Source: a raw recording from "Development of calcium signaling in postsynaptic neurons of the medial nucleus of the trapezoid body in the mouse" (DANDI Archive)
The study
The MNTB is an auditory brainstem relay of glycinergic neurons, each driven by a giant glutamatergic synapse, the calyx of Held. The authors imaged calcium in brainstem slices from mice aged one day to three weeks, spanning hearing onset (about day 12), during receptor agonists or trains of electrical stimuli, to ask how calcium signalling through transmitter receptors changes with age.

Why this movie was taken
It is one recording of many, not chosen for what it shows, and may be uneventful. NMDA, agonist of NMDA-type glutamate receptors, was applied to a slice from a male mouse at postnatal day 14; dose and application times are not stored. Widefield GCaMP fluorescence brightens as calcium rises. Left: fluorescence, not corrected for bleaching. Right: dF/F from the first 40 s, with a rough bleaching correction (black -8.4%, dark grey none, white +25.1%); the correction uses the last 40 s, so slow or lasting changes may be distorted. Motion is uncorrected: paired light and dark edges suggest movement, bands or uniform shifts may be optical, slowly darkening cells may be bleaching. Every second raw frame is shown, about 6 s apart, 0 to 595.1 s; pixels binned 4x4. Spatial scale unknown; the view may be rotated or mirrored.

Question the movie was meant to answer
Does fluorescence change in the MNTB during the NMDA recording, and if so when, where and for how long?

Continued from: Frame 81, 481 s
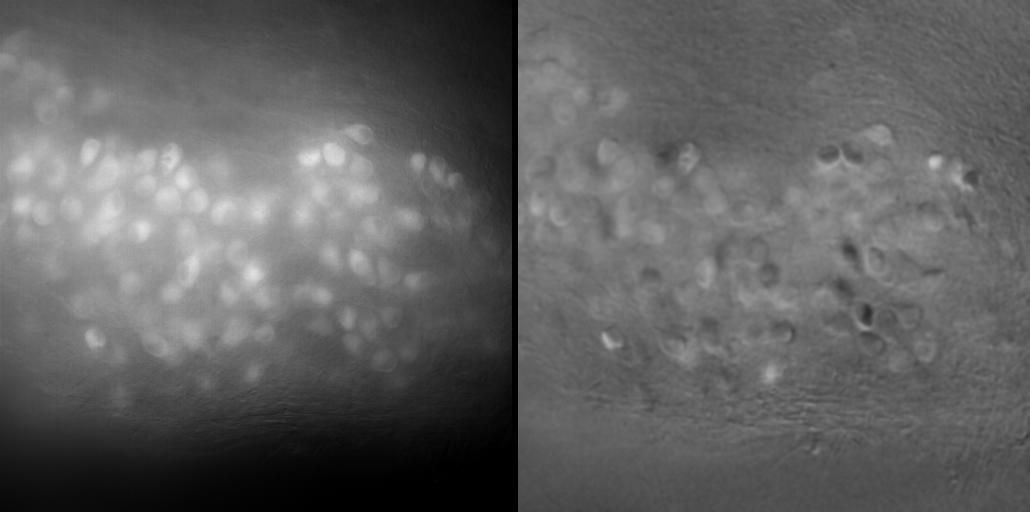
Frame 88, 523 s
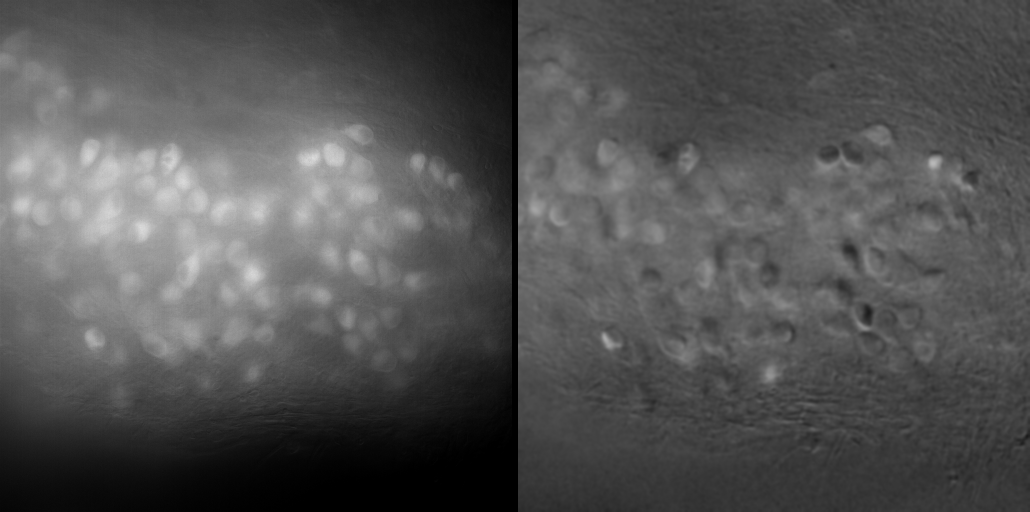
Recovery of the MNTB neurons continues without slowing: over these 42 s the central band loses another 2–3 points of its rise, about the same rate as in the previous two minutes, and no soma begins a new rise. A typical cell now keeps roughly a fifth of its peak signal. At the lower margin near the tapered end, the late-recruited soma that was already fading now nearly merges with its surroundings. Most mid-band cells hold their contrast with their neighbours because cells and haze sink together.

Cell-poor tissue darkens too, so part of the fall is optical, scattered light or bleaching, but the cell band drops more than the tissue beyond the tip, and much faster than it faded at rest. A real fall in calcium is therefore the likely main cause. NMDA-driven entry has probably become small, with pumps and exchangers removing the remaining load, perhaps buffered by calcium released from mitochondria.

The compact soma at the lower mid-band margin, the upper-edge soma of the cluster and one near the tip stay bright relative to their surroundings. They may be holding calcium, but a growing position shift would also brighten one side of such cells, and the bleaching correction makes these shapes hard to judge. The dark somata show no separate change, which gives no sign of signalling of their own.

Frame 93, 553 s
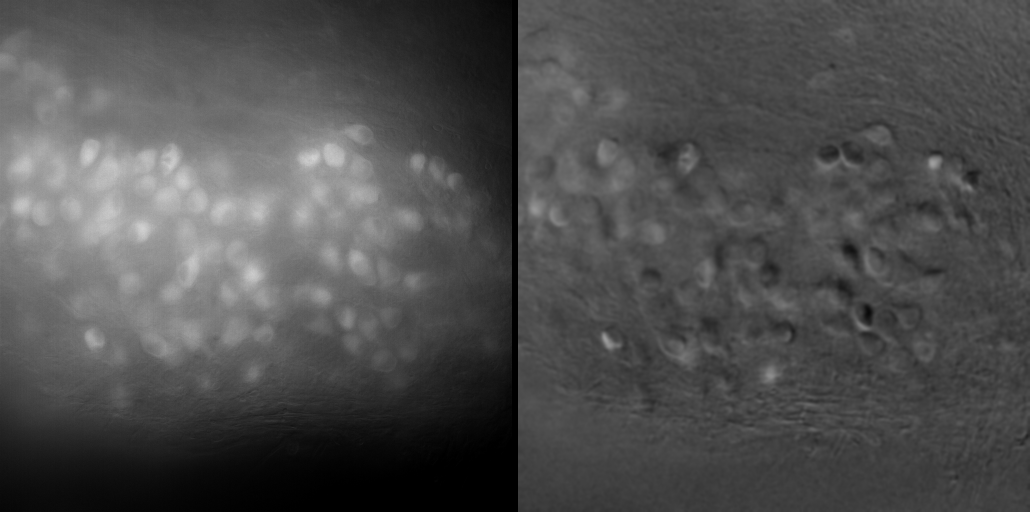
The MNTB band is still losing fluorescence: over these 30 s it drops a further 3 points or so, bringing it close to its starting level, while no soma starts a new rise. Much of the cell-poor tissue also darkens, and brightness there shifts both ways from frame to frame, but the central band, which these shifts barely touch, falls steadily and by more than the tissue beyond the tip. The simplest reading is that calcium extrusion still outpaces entry, with NMDA mostly gone or its receptors passing little current. Filled shapes persist because somata and haze decline together, so unchanged contrast does not mean that calcium has settled.

The outlying group stays slightly paler than its surroundings, which could be a small residual calcium load. The compact soma at the lower margin and the cluster's upper-edge soma also stand out. The bright soma near the tip carries a dark edge on one side, and the paired dark somata keep bright rims along their lower sides, so lasting displacement explains part of these contrasts. Bleaching must contribute something to the fall, and the correction for it is anchored to the end of the recording, so a return to the starting level does not prove that calcium is fully back at rest.

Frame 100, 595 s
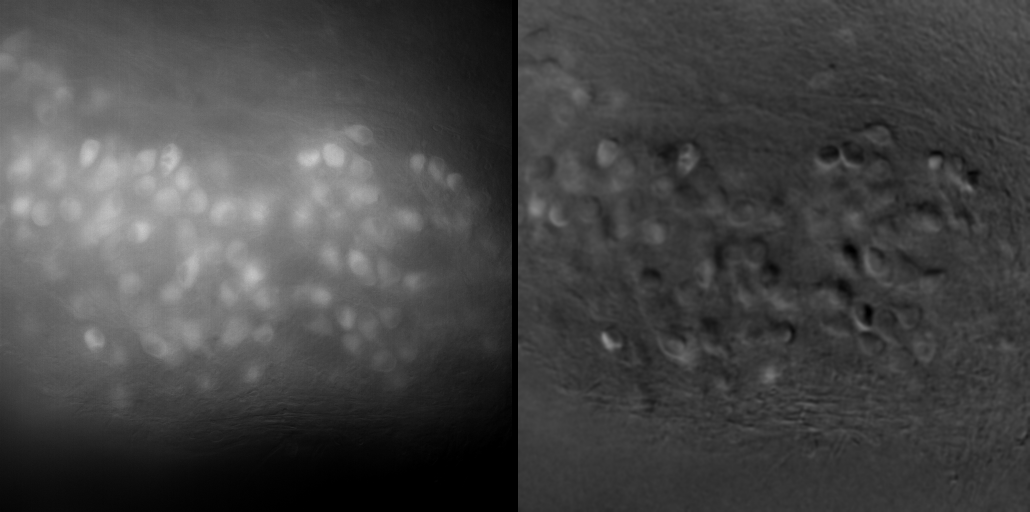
The MNTB neurons end the recording without another calcium rise, and their fluorescence is still sliding as it reaches, and slightly passes, its starting level. The excess of the cell band over the tissue beyond the tip shrinks to almost nothing by 595 s, which fits clearance continuing to the end. Bleaching over ten minutes could hide a small remaining load. The compact soma at the lower mid-band margin now loses some contrast with the tissue around it, as slow extrusion of a retained load would produce, though a small focus change could also dim it. The soma near the tip fades too, but a bright edge sharpens on its neighbour, so movement contributes there.

Over the whole recording, the neurons gave one long response in two stages: scattered onsets at about 150–156 s, then a stronger rise from about 228 s that spread across most of the band by 283 s and included about ten early responders rising a second time. A nearly steady decline followed and lasted to the end. If NMDA caused this, many P14 neurons still have receptors able to drive calcium entry, directly or through depolarisation. Without application times or a receptor blocker, the movie cannot separate these routes or confirm full recovery.

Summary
MNTB principal neurons can take up calcium through NMDA receptors when agonist is bound and depolarisation lifts magnesium block; voltage-gated channels may add to the rise, and pumps and exchangers clear it. The neurons stayed at rest until about 150 s. By 156 s about half a dozen scattered somata had raised their calcium, together with tissue along the upper margin and beyond the tip of the nucleus, and by 174 s fifteen to twenty had done so. Around 180–222 s some early responders faded while others climbed. A second, stronger stage from about 228 s spread across most of the cell band by 283 s. About ten early responders, including the first bright one near the tip, rose again in it, so their fade was not lasting desensitisation.

The band peaked at about 18% above rest at 283–289 s and then fell throughout, only slightly faster opposite the tapered end, while a few late cells still rose until about 331 s. It had lost half its rise by about 450 s, kept about a third at 481 s, and was still falling at 595 s, when it was back near its starting level. Washout, desensitisation and returning magnesium block could each have ended calcium entry.

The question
Yes: fluorescence rises in many MNTB neurons, from about 150–156 s, is broadest around 283 s, and declines at a nearly constant pace to the end of the recording. Single cells vary, some dipping by 192 s and others standing out beyond 430 s. The 0–144 s frames show no filled-cell response; 156, 222, 283 and 433 s show onset, asynchrony, broad activation and partial recovery.

The movie answers when and where clearly, but duration only partly. The decline after 481 s was about ten times faster than the fading before the response and larger in the cell band than beyond it, so it is probably mostly calcium recovery, but bleaching, tissue shift and the end-anchored correction obscure the final baseline. Four other NMDA recordings of the dataset, from animals aged P7 to P14, began to rise at about 155–185 s, and this shared timing favours the applied agonist over spontaneous activity. Without application times or a blocker, it is not proof, and widefield haze prevents a reliable count of responders.

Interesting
1. The response came in two stages, and several neurons rose, dipped and then jumped (234–264 s). This could mark a voltage threshold for magnesium unblock or voltage-gated calcium entry. Other work finds mainly GluN2A/2C receptors in these neurons after hearing onset [PMC5541344]; GluN2C generally weakens magnesium block, so calcium-channel or spike threshold may matter more. The pattern is fairly certain, the mechanism is not. Repeating the recording with tetrodotoxin, calcium-channel blockers or low magnesium, with known NMDA timing, would test it.

2. Several somata, including the two brightest resting neighbours at the upper edge, never rose beyond the haze around them. At the height of the response they looked dark because their surroundings brightened; their own fluorescence was not below rest then. They could lack sufficient receptors, be unhealthy or have saturated indicator, but displacement or scattered light could mask a small response. My confidence in true non-response is low to moderate. Motion-corrected ratiometric imaging, a final ionomycin test and patch recording would help.

3. The tissue along the upper margin and beyond the tip rose within the first half minute, well before most of the band, and then levelled off. Agonist may arrive from that side, or cells and neuropil outside the MNTB may be more sensitive. The order is fairly certain, the source is not. Reversing the perfusion, tracking a dye and using local uncaging would separate these.

